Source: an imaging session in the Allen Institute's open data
# Fast motion drives layer 6 feedback neurons but quiets the dendrites above them

The neurons that carry feedback from visual cortex to the thalamus have a reputation for near silence. In this mouse, which ran for an hour almost without pause, they were dependable responders. Nearly nine in ten of those detected answered a drifting grating, and as a population they answered as strongly at 15 cycles per second as at one.

About 300 µm above the cell bodies, the dendrites of the same cell class behaved differently. Those that responded matched the cell bodies in sensitivity to contrast, but lost about 70% of their response when the grating moved fast. Averaged over all dendrites and directions, fast motion pushed their fluorescence about 1% below its resting level. The two ends of this population therefore report different ranges of speed, and speed also decides what happens when a stimulus ends.

## The cells and the experiment

The Ntsr1-Cre mouse line labels corticothalamic pyramidal neurons in layer 6. From other work, their axons excite both the visual thalamus and the inhibitory reticular nucleus beside it. Within the cortex they recruit inhibitory cells that turn down the other layers (Olsen et al., 2012; Bortone et al., 2014). Their apical dendrites typically end in a tuft around layer 4, where much of the thalamic input arrives. These cells are thus placed to sample the incoming visual signal and to regulate it.

Here they expressed the calcium indicator jGCaMP8s in the primary visual cortex of an eight-month-old male. Six planes were imaged together, 14 times per second. The lower three held 234 cell bodies. The upper three held a mesh of fine processes, from which 168 segments were measured. I call these dendrites, although some may be axons or several branches together.

The logged depths were 48–99 µm for the dendrites and 329–431 µm for the cell bodies. That is far too shallow for layer 6, which others record at 600 µm and below. I therefore rely only on the spacing between planes and take the cells' identity from the mouse line. The spacing would fit tufts in or near layer 4, but that is an inference.

The mouse had no task. It saw 1,092 gratings, each lasting two seconds and followed by one second of grey, plus 28 blank trials. The gratings moved in eight directions. Two blocks varied contrast from 5% to 80% at a drift rate of 1 Hz. Two others varied the rate from 1 to 15 Hz, or 25 to 375 degrees per second, at 80% contrast. The bars had a single width, so speed cannot be separated from flicker rate. Six minutes of grey screen divided the session. The listed stimulus times were one second late, so all timings here follow the display's own signals.

The mouse was moving 99.8% of the time, at a median of 34 cm/s. Everything below describes a running animal, in one session.

## Most cells respond, selectively and dependably

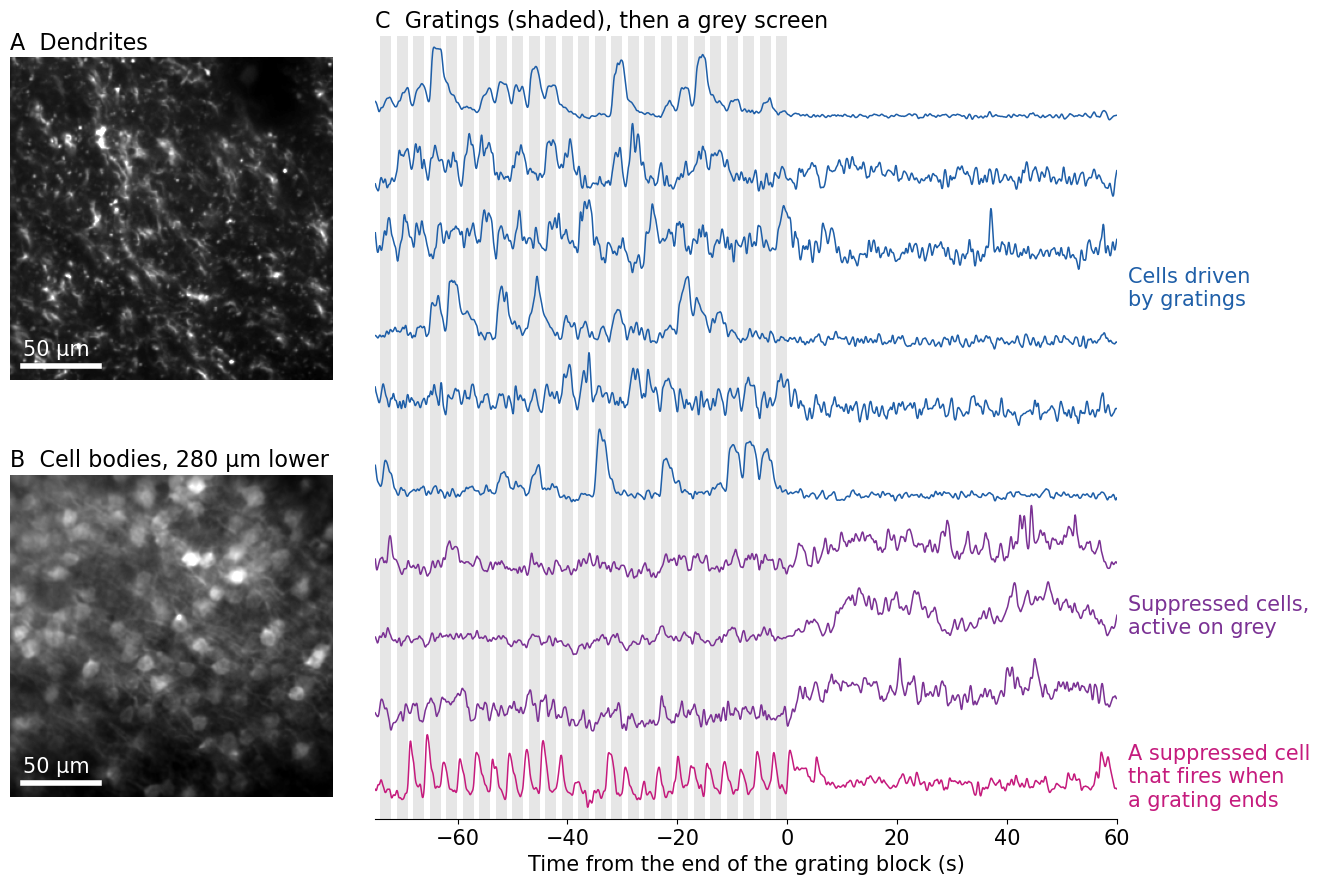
Panels A and B show the two levels of the population, and panel C shows ten cells, each scaled to its own range. Of the 234 cell bodies, 205 (88%) were driven by at least one direction. The share was still 79% after subtracting all of the surrounding glow from other labelled tissue, the neuropil. Cells that never fire are easily missed in calcium images, so these are fractions of the detected cells.

The typical driven cell gave only 10% of its best response when the grating was turned by 90 degrees. Most cared more about the orientation of the bars than their direction of travel: just 27% responded at least twice as well to one direction as to its opposite. A cell's pattern of responses in the first half hour matched that in the second with a median correlation of 0.94.

Together the cells identified the direction of every grating of 20% contrast or more, on trials not used to learn their preferences. At 5% contrast they were right 82% of the time, against 12.5% by chance. Faint gratings took longer to register: the response reached half its plateau in 0.42 s at 5% contrast and 0.10 s at 80%. On the grey screen the driven cells fell to about a tenth of their activity during strong gratings.

In anaesthetised mice, corticothalamic cells fire extremely sparsely and are very sharply tuned (Vélez-Fort et al., 2014). The orientation selectivity is present here, but responding is the rule. Besides the bias of imaging towards active cells, one possible reason is the animal's state, since acetylcholine rises during running and is known to excite this cell class. This mouse hardly ever stopped, so that explanation could not be tested.

## Cell bodies respond to fast motion and most dendrites do not

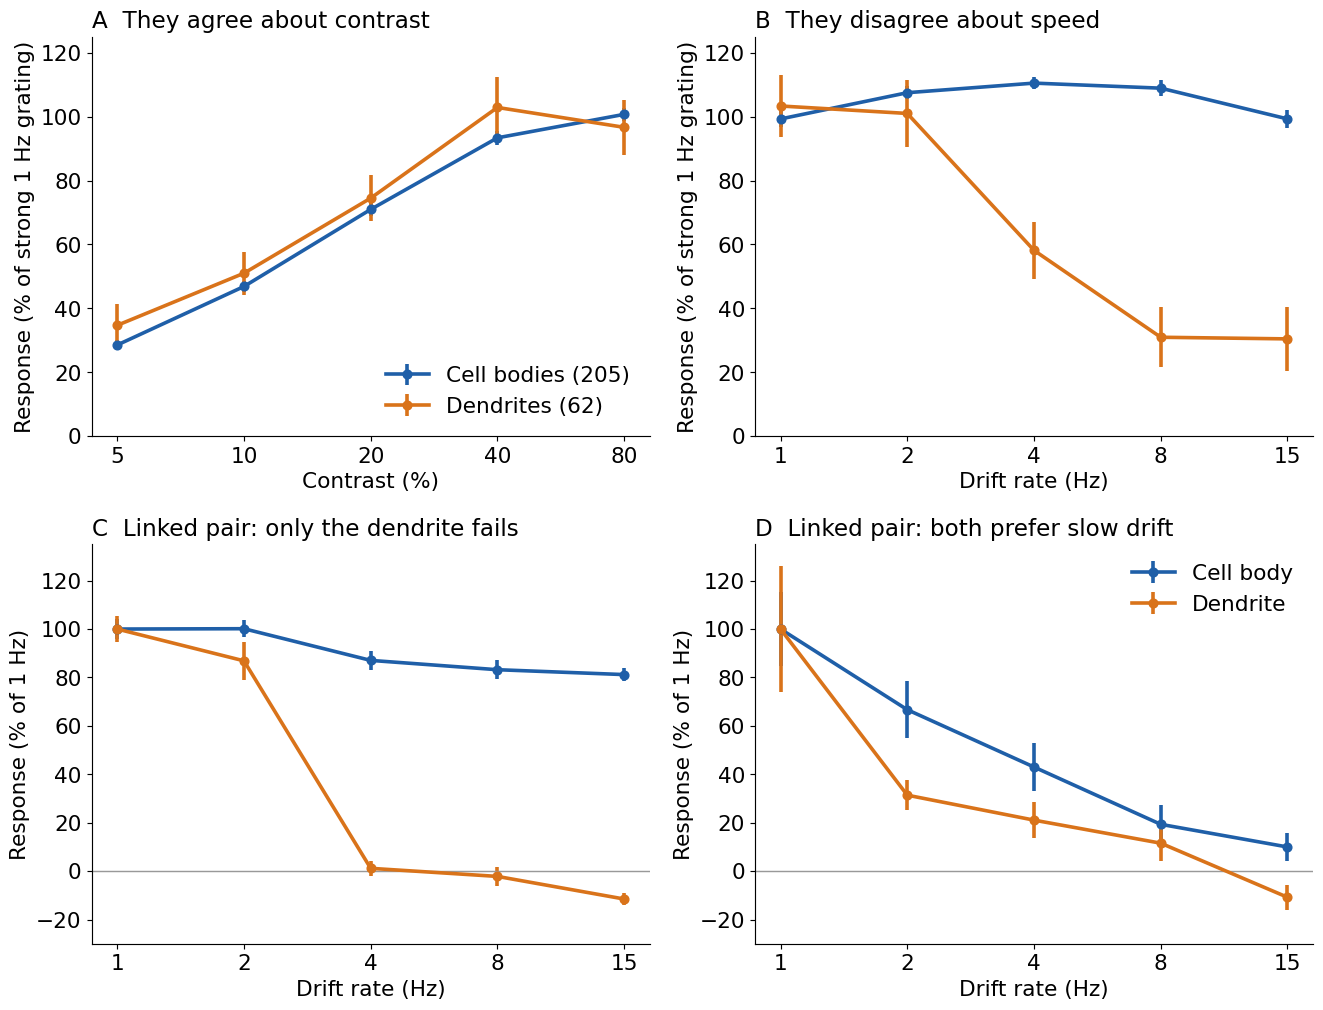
Only 62 of the 168 dendritic segments gave repeatable positive responses, and these were small. A preferred slow grating typically brightened such a segment by 7% and a driven cell body by 47%, so the figure scales each level to its own response.

Contrast affected the two levels almost identically (panel A). Speed separated them (panel B). At their preferred direction, the driven cell bodies gave 109% of their 1 Hz response at 8 Hz and 99% at 15 Hz. Nearly half, 96 of 205, responded best at one of these two rates, and 160 kept more than half their peak response at 15 Hz. For comparison, a general sample of visual cortical neurons in anaesthetised mice preferred about 2.8 Hz and fell to half by 7.7 Hz (Camillo et al., 2020).

The responsive dendrites fell to 58% at 4 Hz, 31% at 8 Hz and 30% at 15 Hz. Forty-five of the 62 preferred 1 or 2 Hz. A twofold preference for slow over fast drift appeared in 61% of these dendrites and only 13% of the cell bodies. There were exceptions: 11 dendrites had an equally strong preference for fast drift.

The split held in uncorrected fluorescence and with the neuropil fully subtracted. It is unlikely to come from dendrites simply needing strong drive, because low contrast weakened them no more than it weakened cell bodies. Nor does the breadth of most cell bodies look like a mere blend of unrelated slow and fast neighbours. Of 148 that responded comparably to both, 123 kept the same preferred orientation. Signal strength may explain a part, since the most weakly responding quarter of cell bodies dropped to 73% at 15 Hz. That is still well above the dendrites.

Three mechanisms could produce this. Fast motion might recruit inhibition that prevents spikes from spreading up the dendrite while the cell body keeps firing. Or slow bars might group spikes into bursts, which in layer 5 neurons reach the tuft better than scattered spikes do (Francioni et al., 2019). The clearest dendritic responses did come in pulses, one per cycle of a 1 Hz grating, with swings about as large as the mean response. Finally, the dendrites that reach this height might belong mainly to a subset of cells that prefer slow motion. Telling these apart requires seeing both ends of one neuron.

## A few dendrites can be linked to a cell body

Some dendrites shared rapid fluctuations with one particular cell body, beyond anything the stimulus explained. The eight strongest links among roughly 47,500 possible pairings had a common geometry. In each, the cell body lay 134–224 µm to the side of the dendrite, and all eight offsets pointed the same way to within 11 degrees. Only about 1.4% of all pairings had such an offset. Parallel dendrites crossing the planes at a slant would give this pattern, whereas light leaking between planes would link points at the same position. The links were modest, with correlations of 0.05–0.26 against at most 0.03 for time-shifted signals, so these are probable matches.

Five of the pairs, involving four cell bodies, shared a preferred direction for slow drift, and at that direction they gave a divided answer. Two cell bodies kept 81% and about 110% of their response at 15 Hz, while their dendrites lost half or all of theirs (panel C above). The other two declined with speed, as their dendrites did (panel D). In a sixth pair, less well matched in direction, fast drift abolished the dendrite's response and nearly doubled the cell body's.

These few pairs hint at a split within single neurons but cannot establish it. Of the three cell bodies that kept responding, only the last was clearly coupled to its dendrite on the grey screen. The cell bodies in panels C and D also responded best of all to fast drift in another direction, which their dendrites ignored, so their signals may include light from a neighbouring cell.

## Fast gratings dim the dendrites, and slow gratings leave a dip

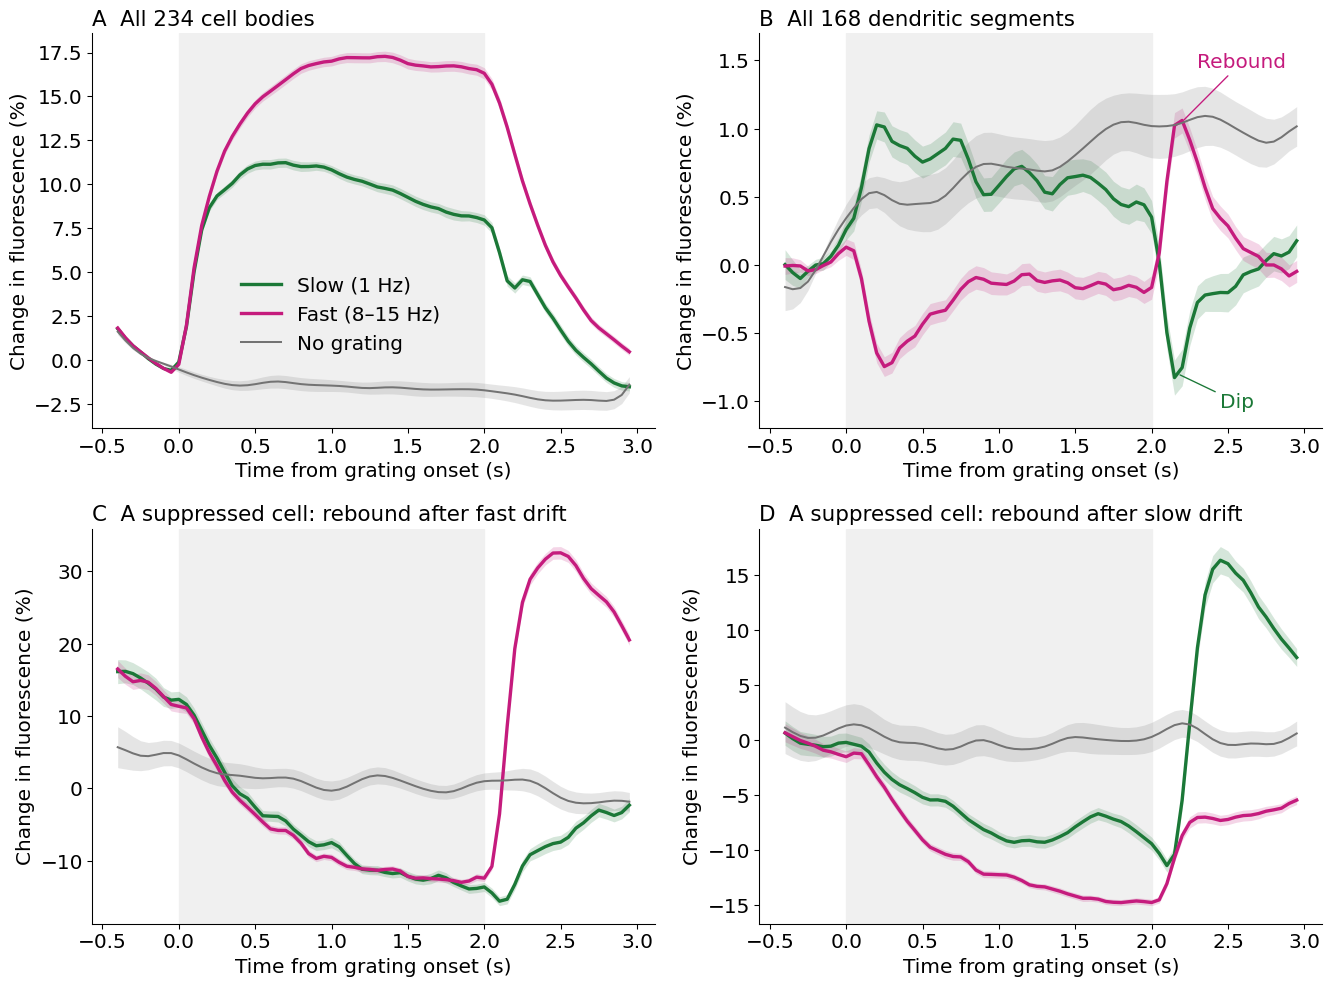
Averaged over all directions, fast gratings brightened the cell bodies even more than slow ones did, partly because the strongest responders favoured high speeds (panel A). The dendrites moved the opposite way (panel B). In the first half second of an 8 or 15 Hz grating they dimmed by 0.6%. On blank trials they brightened by 0.5% over the same interval, as they recovered from the preceding grating. These small changes pool every segment and direction, but they were widespread: 42 of 168 segments dimmed significantly and only three brightened.

When a fast grating vanished, the dendrites sprang back by 1.1%, briefly regaining their level on blank trials. When a 1 Hz grating vanished, they instead dipped by 1.2%. Both changes peaked about 0.15 s after the stimulus ended, and the sign reversed between 2 and 4 Hz. The cell bodies showed a matching notch after slow gratings.

The pattern appeared in all three dendritic planes, in both halves of the session and in uncorrected fluorescence. Gratings did nudge the mouse's running speed, but allowing for this left the effects unchanged. Leakage from the cell bodies would not explain it either, since they brightened at both speeds.

My guess is that rapid change in the image recruits inhibition. A fast grating supplies rapid change continuously, so it holds the dendrites down until it ends. A slow grating supplies little until it abruptly disappears, which would trigger one brief pulse of inhibition. Fast-spiking interneurons are plausible agents, but none were recorded, and a withdrawal of excitation could look the same.

## A minority prefers the grey screen, and some cells signal which speed just ended

Twenty-one cell bodies (9%) were suppressed by gratings and driven by no direction. Their suppression deepened with contrast, and in 16 it covered all eight directions. As a group they became active within two seconds of a grating block ending and stayed active through the six minutes of grey. Nineteen were more active then than during the preceding gratings. The exact count is uncertain, since only nine were significantly suppressed before any correction for neuropil, which itself brightens during gratings.

Suppressed cells made up 6 of the 18 cell bodies in the uppermost of the three lower planes, against 15 of 216 beneath. That hints at a concentration along the top of the labelled layer, though the sample is small. Activated and suppressed corticothalamic cells have been described before (Augustinaite and Kuhn, 2020). Their coexistence means that the thalamus probably receives feedback on a blank screen too, from a different set of neurons.

The less expected result was how selective the responses to a stimulus ending were. Twenty-five cell bodies, six of them from the suppressed group, rose above their blank-trial level after a grating disappeared. Thirteen did so after fast drift, twelve after slow drift, and none after both. Eighteen of these responses were also clear in uncorrected fluorescence.

The cell in panel C above dimmed equally during slow and fast gratings, yet rose to 30% above its resting fluorescence only after fast ones. The cell in panel D overshot its resting level only after slow gratings, although fast ones dimmed it more. Many of the others did not dim at all. A simple rebound from inhibition therefore fits poorly, though calcium cannot show how deeply a silent cell is inhibited. The cells may instead receive excitation from separate slow and fast pathways that respond when their stimulus stops. All twelve responses after slow drift depended on the orientation that had just vanished, so another guess is that they answer an afterimage, which fast bars would not leave.

## Repetition weakens responses, most clearly at their start

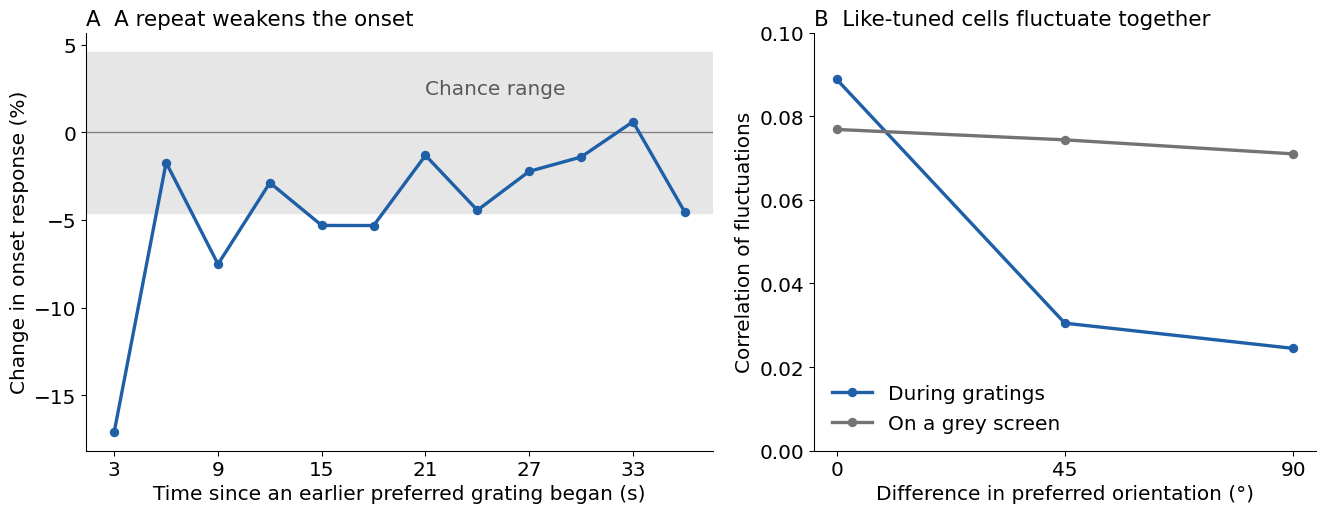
When a cell's preferred grating came twice in a row at high contrast, its fluorescence response in the first half second fell by 9%, allowing for calcium left over from the first response. Its inferred firing fell by 17% (panel A), an estimate that the leftover calcium may inflate. A preceding grating of the same orientation moving the opposite way had about half to three-quarters of the effect. Faint gratings suffered more. On the 12 occasions when one of 5–20% contrast followed one of 40–80% in the same direction, the onset response fell by about 25–40%, depending on the measure, and the later response by about 15–20%.

A smaller loss at onset, averaging about 4%, followed preferred gratings shown 6–18 s earlier. Gratings yet to be shown had no such effect, as expected of a real aftereffect.

The sustained response to strong gratings was more stable. During the last second of a repeat it was down by only 4–5%. The surrounding block made little difference to it either. The same strong, slow grating evoked sustained responses within about 1% of each other (standard error 2%) whether it came among mostly faint gratings or uniformly strong ones, although inferred firing at onset was 9% lower among the strong ones.

Depression at recently used synapses, or a slow potassium current in recently active cells, could blunt responses in this way. For strong stimuli, recent history seems mainly to affect how briskly the feedback begins. For faint ones it also lowers the level reached.

## Cells fluctuate with their like, wherever they sit

Orientation preferences were intermingled. Cells within 40 µm of each other shared a preferred orientation in 21% of pairs, and cells more than 160 µm apart in 25%, which is the chance level. Near neighbours fluctuated together slightly more than distant cells, but that difference vanished with the neuropil fully subtracted.

Tuning mattered more than position (panel B above). Trial-to-trial fluctuations correlated at 0.089 between cells with the same preferred orientation and 0.024 between cells with perpendicular preferences. The gap survived allowance for neuropil, running and the previous stimulus, at 0.044 against 0.007. Running speed itself explained only about 0.5% of a typical cell's trial-to-trial variance.

On the grey screen the advantage of shared tuning almost disappeared, with correlations of 0.077 and 0.071. Like-tuned cells thus gave little sign of forming groups that activate on their own. They more probably share orientation-selective input whose strength varies from trial to trial. Eye movements, which were not measured, could supply some of that variation, and low activity on the grey screen could hide weak coupling.

## What the thalamus would hear

In this running mouse, the corticothalamic cells carried a sustained, orientation-specific account of the stimulus that scaled with contrast and held up across a fifteenfold range of speed. Smaller groups of cells marked the absence of a pattern, or the end of slow or fast motion. The upper dendrites mostly reported the slow part of that range. If the split proves to lie within single neurons, then the speed of the visual scene would determine whether a cell's firing reaches its own tuft, and so perhaps which of its synapses can be strengthened. This session raises that possibility but does not settle it.

